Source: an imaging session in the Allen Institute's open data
# Motor cortex cells that wait for the tongue

A mouse was asked to bring a water spout to its mouth using one neuron in its motor cortex. For 26 trials it failed, and the 19 recorded cells showed little activity. The experimenters then gave control to a second neuron. The first reward came 6.3 seconds into the next trial, and 77 more followed.

This looks like instant learning, but the cells point to another explanation. They became active when the mouse licked the spout, and strongly so only when the spout was already close. The first neuron was therefore in a bind: it had to fetch the spout, yet it seldom burst without it. The second neuron was much the same, but its threshold lay so low that measurement noise carried the spout most of the way. The cell then tended to burst during licking, and often finished the job. Over the next 26 minutes this rewarded neuron grew weaker, as did the population's response to drinking.

## The circuit and the task

The cells lay about 125 µm deep in primary motor cortex, near the top of layer 2/3, in a female mouse almost six months old. She expressed the red calcium indicator jRGECO1a under the Thy1 promoter, so the cells are presumed to be excitatory neurons. She had also been injected with a green indicator aimed at noradrenergic axons, but no trace here is identified as coming from those axons. Her earlier training is not documented.

Activity is given as the percentage rise in a cell's fluorescence above rest. It is an indirect measure of spiking, sampled about 19 times a second.

Each trial began with the spout withdrawing and a tone. Whenever the controlling neuron's fluorescence exceeded a threshold, the spout could advance in steps of 0.68 mm, more often the brighter the cell. Nine steps within ten seconds made water available at the next lick. The tongue could usually reach the dry spout after four or five steps. Only licks that made contact were registered.

Cell A had control for two short blocks, totalling five and a half minutes. Cell B then had control for 133 trials. In a preprint describing this task, mice improved within tens of trials, and the controlling neuron increased its activity more than the cells around it (bioRxiv, 2026, PMC12991118). That is the expectation against which this session stands out.

## Licking the spout switches the population on

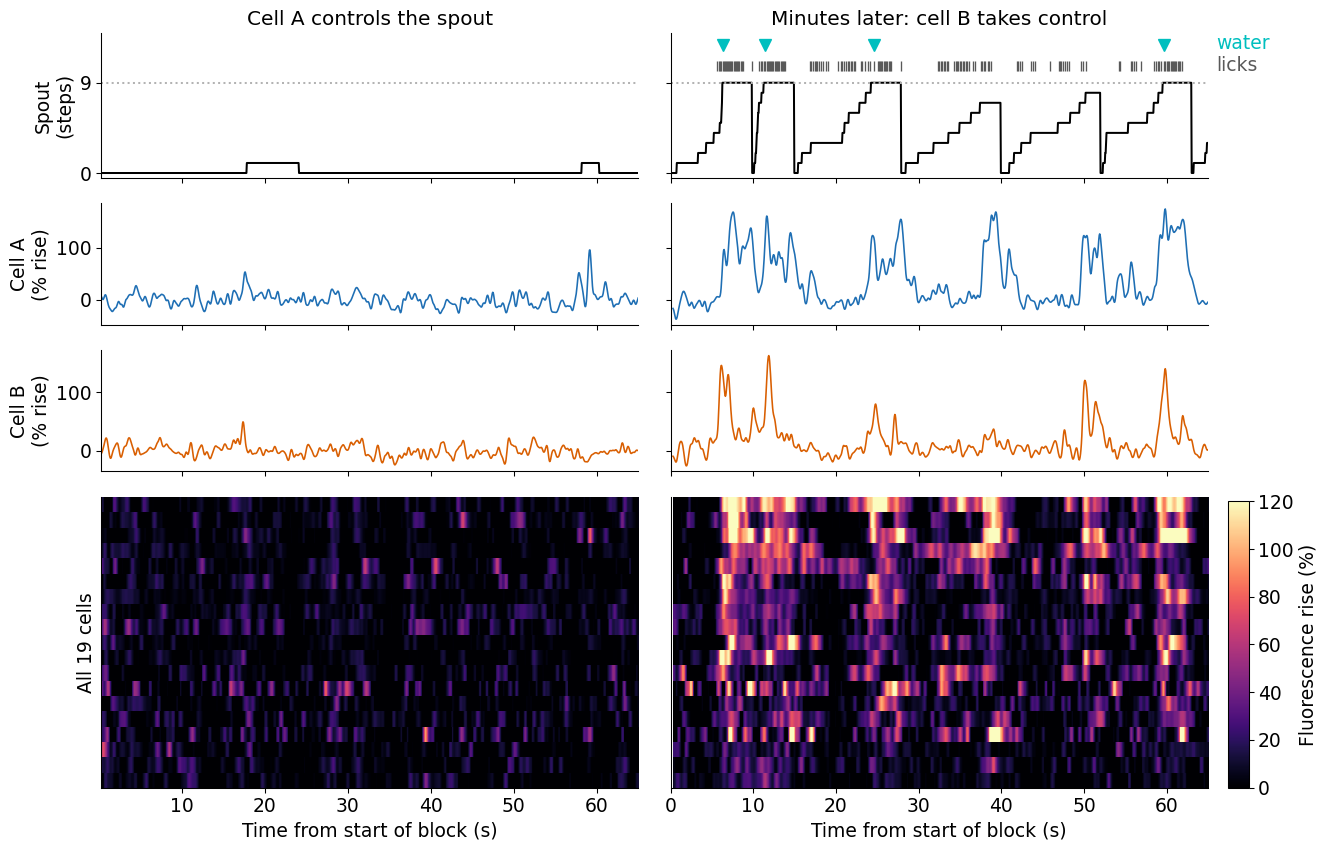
While cell A had control, the spout never advanced more than two steps in a trial, and only one tongue contact was registered. Whether the mouse licked at the air is unknown. The population's mean fluorescence rose more than 20% above rest for just 0.2% of that time. The tone and trial onset raised it by about 3%, with no clearly reliable response in any single cell.

Under cell B, the population was equally quiet for the first five seconds, while the spout crept forward four steps. The tongue touched it at 5.6 s and the population rose at 5.8 s. The last five steps then came within a third of a second. The circuit was thus responsive before the block had delivered any water.

The pattern held for the whole block. During eight minutes of accumulated waiting, with the spout still distant and no licks, the population never exceeded the 20% level. In the three seconds after water it exceeded that level 97% of the time. All 19 cells rose during drinking, by a median of 36% and a range of 6% to 108%. Cell A, of no use when it had control, became one of the three most active. When the spout withdrew after a drink, population activity halved in about 0.4 s.

The timing of tongue contacts alone predicted 76% of the variance in mean population activity on held-out trials. Spout position, which goes closely with licking, predicted 66%, and time since the trial began only about a quarter. The brain did shift by about half a micrometre during drinking, but measured motion added nothing to the prediction from licks. A diffuse glow from surrounding tissue is also an unlikely main source, since one cell barely responded and the others followed distinct time courses.

General arousal fits poorly too, because the cells returned to rest between bouts of licking in a mouse that was earning water. The likeliest drive is tied to the mouth, or to a movement that closely accompanies licking.

## A near spout drives the cells far more than a distant one

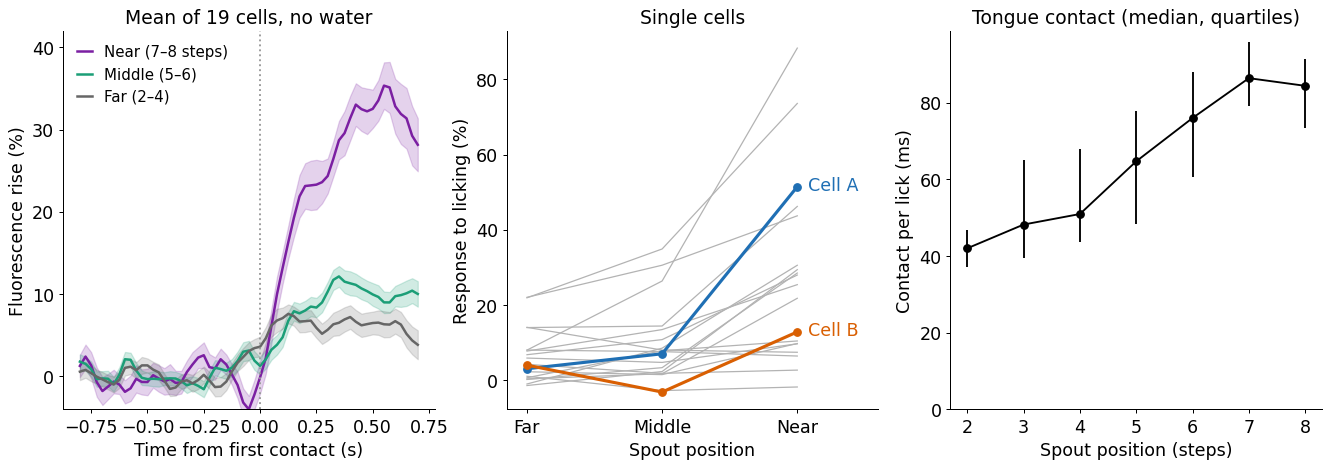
The creeping spout provided a natural experiment, because the mouse began bouts of dry licking at many distances. With the spout two to four steps in, the start of a bout raised population activity by 6% (74 bouts). At five or six steps the rise was 9% (92 bouts). At seven or eight steps it jumped to 27% (33 bouts). About 2.4 mm of spout travel thus multiplied the response more than fourfold, with no water delivered.

The mouse did lick more at a near spout, but that explains only part of the difference. Among bouts opening with at least three quick licks, the far and near responses were still 9% and 28%. Bouts from the same part of the trial gave 10% and 27%. Nearness alone did little: with the spout at seven steps and no licking, activity was at most 2% higher than with the spout far away.

Ten of the 19 cells depended significantly on distance after allowing for lick number and elapsed time, and all ten preferred the near spout. They differed in how much they needed. Two cells already answered distant licks with rises above 20%. Cell A went from 3% for far licks to 51% for near ones. The most strongly driven cell went from 8% to 87%.

Two observations fit touch as the cause. The tongue stayed on a near spout for a median of 86 ms per lick, against 50 ms on a distant one. The population response also began at about the moment of first contact and reached half its size roughly 0.1 s later. A glancing touch with the tongue tip may recruit only the most sensitive cells, and fuller contact may push the rest over threshold.

This remains an interpretation. The timing is uncertain by about 0.1 s, enough to hide a command to move the tongue, and contact duration did not account for all of the distance effect. A near spout may also touch the lips or whiskers, change the shape of the lick, or raise the expectation of water. Other work shows that tongue and jaw motor cortex encodes the direction of licking (Neuron, 2019, PMC6859494), and that sensory input from a moving limb shapes the activity of motor cortex neurons (PLoS Biology, 2026, PMC13089743). Movement and its sensory feedback are both plausible sources here.

## Noise brings the spout within reach, and cell B finishes

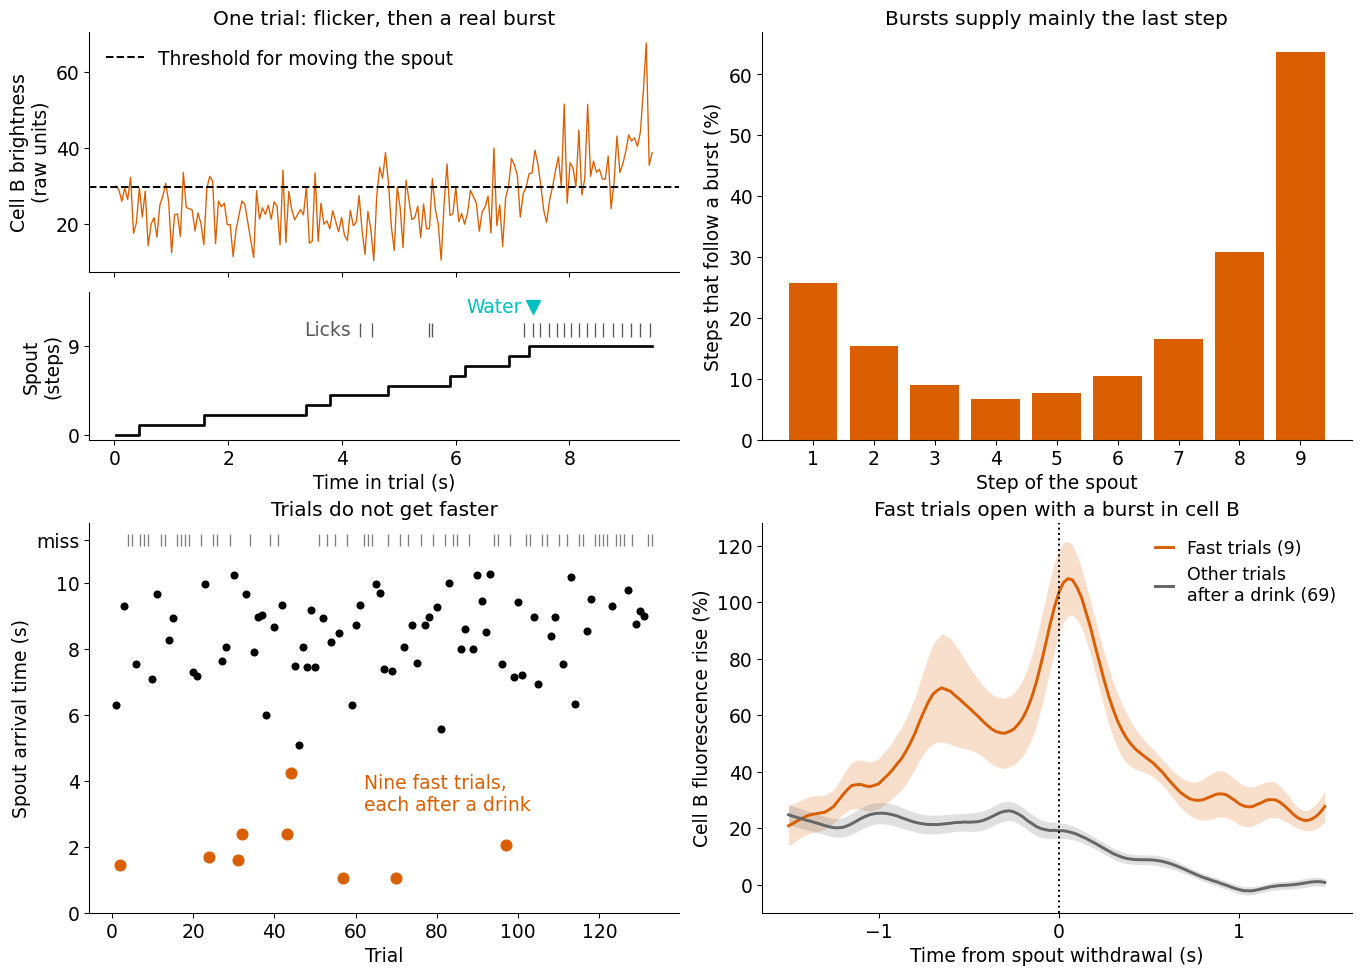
If the cells wait for licking, something else must start the spout moving. Cell A's threshold stood at least three standard deviations above its resting signal. Cell B's stood only 1.4 above, so its resting signal crossed the line in 9% of frames. This flicker was almost unrelated from one frame to the next (correlation 0.04). That is the mark of detection noise, since a real calcium signal lasts several frames. The flicker advanced the spout by 0.64 steps per second while the mouse waited, or six to seven of the nine steps in a full trial.

Only 23% of all steps followed a detectable burst in cell B, meaning a sustained rise well clear of the noise. On ordinary trials, bursts preceded 7–10% of the third to sixth steps but 64% of the ninth. Ten rewards were won with no detectable burst before any step.

The bursts that helped mostly came during licking, typically about a second into a bout. Of 70 that began during the spout's approach, 80% started within half a second after a contact. Such moments filled only 29% of the whole approach, but about 60% of the time at the spout positions where bursts occurred, so nearness accounts for much of the link. Cell B was bursting for 21% of the time spent licking a near spout, but only 2% of the time spent licking a more distant one. That contrast is partly circular, because the cell itself brings the spout near. Its response to the very start of a near bout was a modest 12%. Still, licking a near spout roughly doubled the rate of stepping, to 1.4 per second, while licking a distant one made no difference.

The probable mechanism is positive feedback that runs through the apparatus and the body. Noise brings the spout close, licking excites cell B, and cell B brings the spout closer still.

The mouse won 78 of 133 trials, or 59%. A simulation of the spout driven by resting flicker alone won roughly a tenth to a third, so real activity probably earned a substantial share. That estimate is fragile. Cell B's resting signal had been 5% brighter in the earlier blocks, and replaying that stretch under its later threshold won about 70% of simulated trials. The success rate by itself is therefore weak evidence of neural control.

## The fastest successes borrow from the previous drink

Most successful trials were slow, with the spout arriving after a median of 8.6 s. Nine were much faster, at 1.0 to 4.2 s, and these look most like deliberate control.

All nine directly followed a reward. None occurred among the 55 trials that did not (p = 0.01). In the half second before these trials began, cell B averaged 61% above rest, compared with 26% before other trials that followed a reward, although three of the nine showed no such head start. The cell then climbed to about 110% just as the spout withdrew, while on the other trials it faded.

A burst at the very end of one drink had apparently spilled into the next trial. In eight of the nine, the spout advanced at least seven steps within 1.3 s. The first such trial was the second of the block and the last was the 97th. The mouse did not turn this shortcut into a habit.

## Water interrupts some cells and recruits others

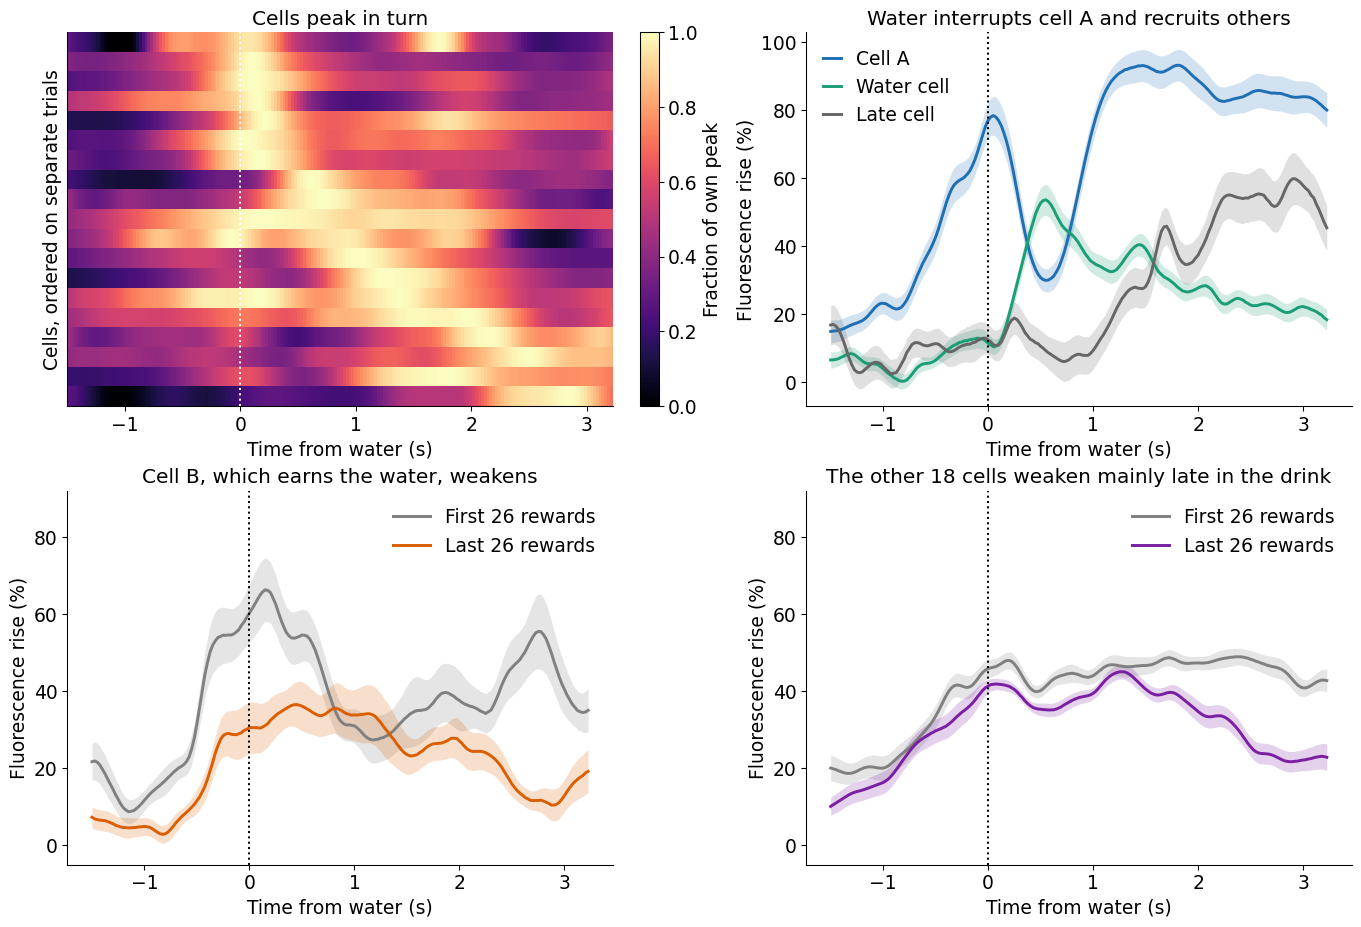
Although the cells rose together on the scale of a trial, they took turns during the drink. Eight peaked within 0.2 s of water delivery, at the climax of the approach. Two peaked at 0.6–0.7 s, six between 1 and 2 s, and three between 2 and 3 s. The order was similar in separate halves of the trials (rank correlation 0.67).

Cell A behaved most strangely. It stood 75% above rest as water arrived, fell to 32% about half a second later, and then rebounded to 94%. The fall occurred on 72 of 78 rewards. At the bottom of this notch the mouse was licking at 7.5 contacts per second, up from about four before the water. The notch was just as deep when licking continued without a pause.

Some decline is expected after any peak. During dry licking that began from a similar level, however, cell A slipped only from 66% to 47%. At least four other cells also fell further after water than after matched dry licks. One dropped from 60% to 28% with water but stayed at 55% without it. These were interruptions of ongoing activity, and no cell was held below its resting level during drinking.

One cell did the reverse. It was nearly indifferent to the onset of dry licking, with a rise of 3% even at a near spout. After water it climbed from 13% to 52%, reaching half its rise in about 0.3 s. Its peak coincided with cell A's trough. Another cell stayed near 10% through the first second of drinking and reached 59% only in the third, perhaps following swallowing or the emptying of the spout.

The cells thus distinguish dry licking, the arrival of water and the later drink. One possible cause is mechanical. Contacts shortened from 85 to 66 ms just after water arrived, which could briefly unload cells that depend on firm touch. Another is a reward signal acting through local inhibition. Reward rapidly activates VIP interneurons, which inhibit other inhibitory cells, across much of the cortex (eLife, 2022, PMC9683790), and such a signal could shift activity between groups of neurons. No interneurons were identified here, so that link is a guess.

## The rewarded neuron weakens, and not alone

The lower panels of the last figure show the opposite of what conditioning should produce. Cell B's activity around the moment of success fell from 57% over the first 26 rewards to 27% over the last 26. The decline ran across the block (rank correlation −0.52) and, at that point in the trial, was the most consistent trend of any cell.

Performance showed no lasting gain. The mouse won 55%, 70%, 64% and 47% of trials in successive quarters. The early rise resembles published learning but is within chance variation for so few trials. The median arrival time lengthened from 7.6 s in the first quarter to 9.0 s in the last, partly because the fast trials disappeared.

At the moment of success the population fell only from 43% to 39%. Six cells weakened, including A and B, while three strengthened. One with no influence on the spout rose from 48% to 69%. The drink itself showed a broader loss. Over the three seconds after water the population fell from 46% to 35% (rank correlation −0.63), with nine cells weakening and only one strengthening.

Fading of the indicator is an unlikely explanation for cell B, whose resting brightness was the same in the first and last quarters. The field drifted sideways by about 3 µm, but the response did not recover when that offset was removed late in the block. The mouse licked slightly more just before late rewards, so lick number does not explain cell B's loss at that moment. Her overall effort did flag, however. Dry licks fell from 11 to 8 per trial, and licking late in the drink slowed from six to five contacts per second.

Cells that responded little to distant licks tended to lose the most, though this rests on only 19 cells (rank correlation 0.52). Contacts just before water also shortened from 97 to 84 ms over the block. Waning thirst, a gradually lighter lick or adaptation to repeated touch could each remove drive from the cells that need the most. It is also possible that steps caused by noise gave the brain too little information about which neuron mattered.

## Rest carries a faint trace of the drinking pattern

The failed blocks show the same cells with tones but no water and almost no contact. The median cell produced only two clear calcium events in five and a half minutes, and the busiest produced 13, though noise would hide sparse spiking. The cell most strongly driven by drinking produced none, giving no hint that it would double its fluorescence during a typical drink.

Pairs of cells were weakly correlated at rest, averaging 0.12 against 0.39 in the rewarded block, where the cells switched on and off together with licking. Yet pairs that fluctuated together at rest tended to do so in the task (correlation across pairs 0.33, p = 0.005). Cell A and one partner formed the tightest pair in the task, at 0.80, and the second tightest at rest, at 0.36. Shared inputs or local connections that existed before the day's first reward could explain this. So could unrecorded mouth movements, or light shared between nearby cells.

## What this session adds

These are 19 hand-picked cells in one mouse. They may have been chosen because they were conspicuous during drinking, so their near-unanimous response should not be read as typical of motor cortex. Whisker, jaw and limb movements were not tracked.

Within those limits, the cells followed what was happening at the mouth: how close the spout was during a lick, whether it was wet, and how far the drink had progressed. There was little sign that the mouse could summon them in advance. Cell A's failure and cell B's success are best explained by their different thresholds, which decided whether the spout ever came close enough to excite them.

